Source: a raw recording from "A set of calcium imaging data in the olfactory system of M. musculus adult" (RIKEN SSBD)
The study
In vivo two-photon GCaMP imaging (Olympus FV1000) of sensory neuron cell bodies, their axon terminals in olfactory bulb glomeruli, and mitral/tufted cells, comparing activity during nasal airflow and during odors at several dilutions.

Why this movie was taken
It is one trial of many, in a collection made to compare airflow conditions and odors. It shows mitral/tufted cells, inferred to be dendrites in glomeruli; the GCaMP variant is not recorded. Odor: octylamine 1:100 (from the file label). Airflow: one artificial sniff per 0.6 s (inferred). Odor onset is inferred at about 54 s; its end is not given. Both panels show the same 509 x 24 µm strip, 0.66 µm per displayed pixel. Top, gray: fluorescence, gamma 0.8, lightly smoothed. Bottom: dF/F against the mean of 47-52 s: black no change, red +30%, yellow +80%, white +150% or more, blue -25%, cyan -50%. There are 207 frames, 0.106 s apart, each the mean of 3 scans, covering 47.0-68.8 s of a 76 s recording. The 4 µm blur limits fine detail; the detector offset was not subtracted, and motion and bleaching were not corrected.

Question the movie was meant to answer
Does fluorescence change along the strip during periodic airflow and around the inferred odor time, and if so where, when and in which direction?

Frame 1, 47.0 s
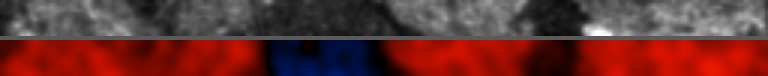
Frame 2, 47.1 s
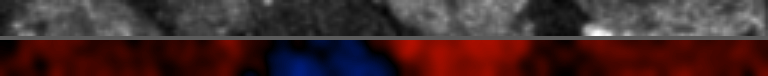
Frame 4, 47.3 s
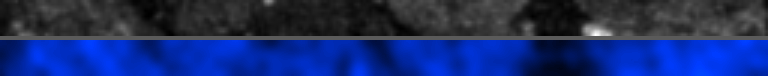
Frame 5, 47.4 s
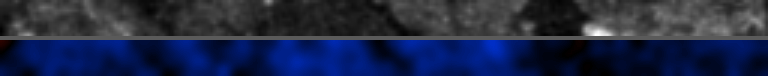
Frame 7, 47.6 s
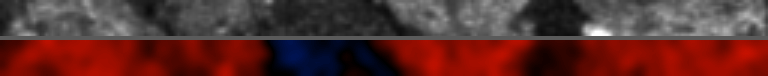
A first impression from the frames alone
A glomerulus that ignores air pulses becomes strongly sniff-locked once odor arrives and stays locked about 8 s after probable odor end. Seen: for 8 s before odor the dim territory wanders slowly with no consistent 0.6 s rhythm while its neighbours cycle. From about 55.4 s it cycles at 0.6 s without a phase break to the last frame, still swinging about 15-46% above its mean. Known: many, but not all, sensory neurons respond to airflow, so an air-insensitive glomerulus is plausible. Inference: pulsed flow gates odor access to receptors that are not pressure-sensitive, or the odor leaves the dendrites more excitable so that subthreshold airflow input becomes visible. The second option would mean that odor history decides whether a glomerulus encodes sniffing.

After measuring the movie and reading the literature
Odor makes a quiet glomerulus follow air pulses
In two of two trials with rhythmic air puffs, one small unit of a mouse's smell center that had followed the puffs weakly or not at all began following them strongly when an odor came and kept on for about 8 seconds after it apparently ended, while in two of two trials with steady air the lingering response was smooth; whether the cause is a change in the nerve cells or leftover odor is untested.

What cannot be tested comes first: residual odor, blank trials, sensory terminals and post-odor flow stops are unavailable, so the cause stays open. The count is one territory in one field, with two trials per airflow condition.

In Oca28 a glomerulus-sized patch of mitral/tufted dendrites is nearly arrhythmic before octylamine: 5% modulation, no larger than at unrelated frequencies, while its neighbours swing by 37-41% with every artificial sniff. At about 55.3 s it brightens several-fold within one cycle. It then cycles at 21%, and still at 24% after the odor apparently ends near 61 s. Strong locking during and after odor occurs in 2 of 2 periodic trials. It survives subtraction of the dark-gap signal, and saturation, repeated frames and motion do not explain it. Averaging three scans changes a 0.6 s rhythm by only 5%.

The 'before' is less secure. Oca27 has a 19% rhythm before odor, and relative modulation after odor is no larger, 17%. Much of that early rhythm may be bleed: dark-gap subtraction brings it close to the noise level. The territory is thus weakly or not at all locked beforehand, depending on trial and correction. Nor is locking continuous in phase: in 2 of 2 trials the peak moves about 80 ms later after odor.

Under continuous airflow the same slow after-response is present but smooth in 2 of 2 trials, so the post-odor rhythm depends on pulsed air. During odor in those trials neighbours pulse at 30-34%, while this territory shows 3-4%, which vanishes after dark-gap subtraction. This suggests that it follows odor pulses poorly in steady air, but delivery and flow differ between conditions.

Two explanations are about equally likely. Odor may raise excitability or relieve inhibition so that weak airflow input becomes visible (about 40%), or leftover odor may be delivered or cleared by each pulse (about 40%). The evidence splits: post-odor amplitude tracks the fading response in Oca28 (r = 0.97), as leftover odor predicts, but not in Oca27 (r = -0.07). Indicator non-linearity could explain Oca27 but not easily Oca28. A lasting odor memory is unsupported.

Odor-recruited respiration locking is known: 13 of 24 non-oscillating rat mitral/tufted cells gained an oscillation during odor (PMC3432043). Coupling is also known to depend on glomerulus and odorant (PMC8059884). What remains possibly new is one glomerulus whose airflow-dependent locking outlasts odor by about 8 s. The probable source paper could not be read and may show it.

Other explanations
1. Residual odor in tubing or mucus, delivered or cleared by each air pulse: about 40%. For: amplitude tracks the after-response in Oca28 (r = 0.97); steady air would give a smooth decay; neighbours A and B are suppressed after odor and recover over the same seconds; E and F phases also stay shifted. Against: no such tracking in Oca27 (r = -0.07); relative rhythm grows as D decays (22 to 27%, 13 to 23%); D hardly follows odor pulses in steady air. Flow and delivery differ between conditions, so none of this decides.
2. Indicator non-linearity or a fixed fluorescence floor: about 12% as main cause. For: constant relative modulation in Oca27. Against: in Oca28, even a floor at the pre-odor minimum (0.056) leaves about 11% before against 24% after (inference).
3. Motion, bleed or display artefact: under 5% for the post-odor rhythm, which survives dark-gap subtraction and has its own phase. Bleed is a serious rival for Oca27's PRE-odor rhythm.
4. Lasting odor-history change across trials: under 5%. If file order is time order, the later trial (Oca28) had less pre-odor locking (1 comparison).

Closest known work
Nearest: PMC3432043 (opened). Rat mitral/tufted intracellular recordings; 13 of 24 cells with no respiration-locked membrane oscillation gained one during odor. Same: odor turns an unlocked bulb output unit into a locked one, with input and excitability as proposed causes. Differs: single cells, free breathing. Against my reading: depolarization did not raise the overall fraction of oscillating cells. Left as new: in one glomerulus, locking that outlasts odor by about 8 s and is absent in steady air.
PMC8059884 (opened): glutamate input to mitral/tufted dendrites is inhalation-locked or tonic depending on glomerulus and odorant; some responses outlast odor. Does not isolate airflow. It cites Matsumoto 2009 (persistent discharge) and Patterson 2013 (odor afterimage), neither opened.
PMC3027679 (opened): nasal flow makes some mitral/tufted cells respiration-patterned; no post-odor unmasking in the passages read.
PMC7378796 (opened): sniff-locking of sensory neurons and bulb outputs; cites Iwata 2017.
PMC5719977 (not opened, abstract only): mitral responses on background odor; a different question.

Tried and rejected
Rejected: indifference to air as a stable property (1 of 2 trials only); 'no phase break' (2 of 2 against); lasting odor-history effect (unsupported). Checked and insufficient for the post-odor rhythm: motion, saturation, repeated frames, bleed from tissue. Averaging three scans reduces a 0.6 s rhythm by only 5% (gain 0.95) and acts equally on all territories and times, so it cannot create the change. Gray-panel measurements avoid the dF/F baseline and its 4 um blur; the panel's unsubtracted offset remains and was bracketed. The excerpt ends at 68.8 s, so the end of locking is unseen. A 0.62 s fit gave drifting phases and was replaced by 1.665 Hz. The matched-brightness test (spontaneous bump, 7%, against 27% late) is weak because the bump is only half as bright.

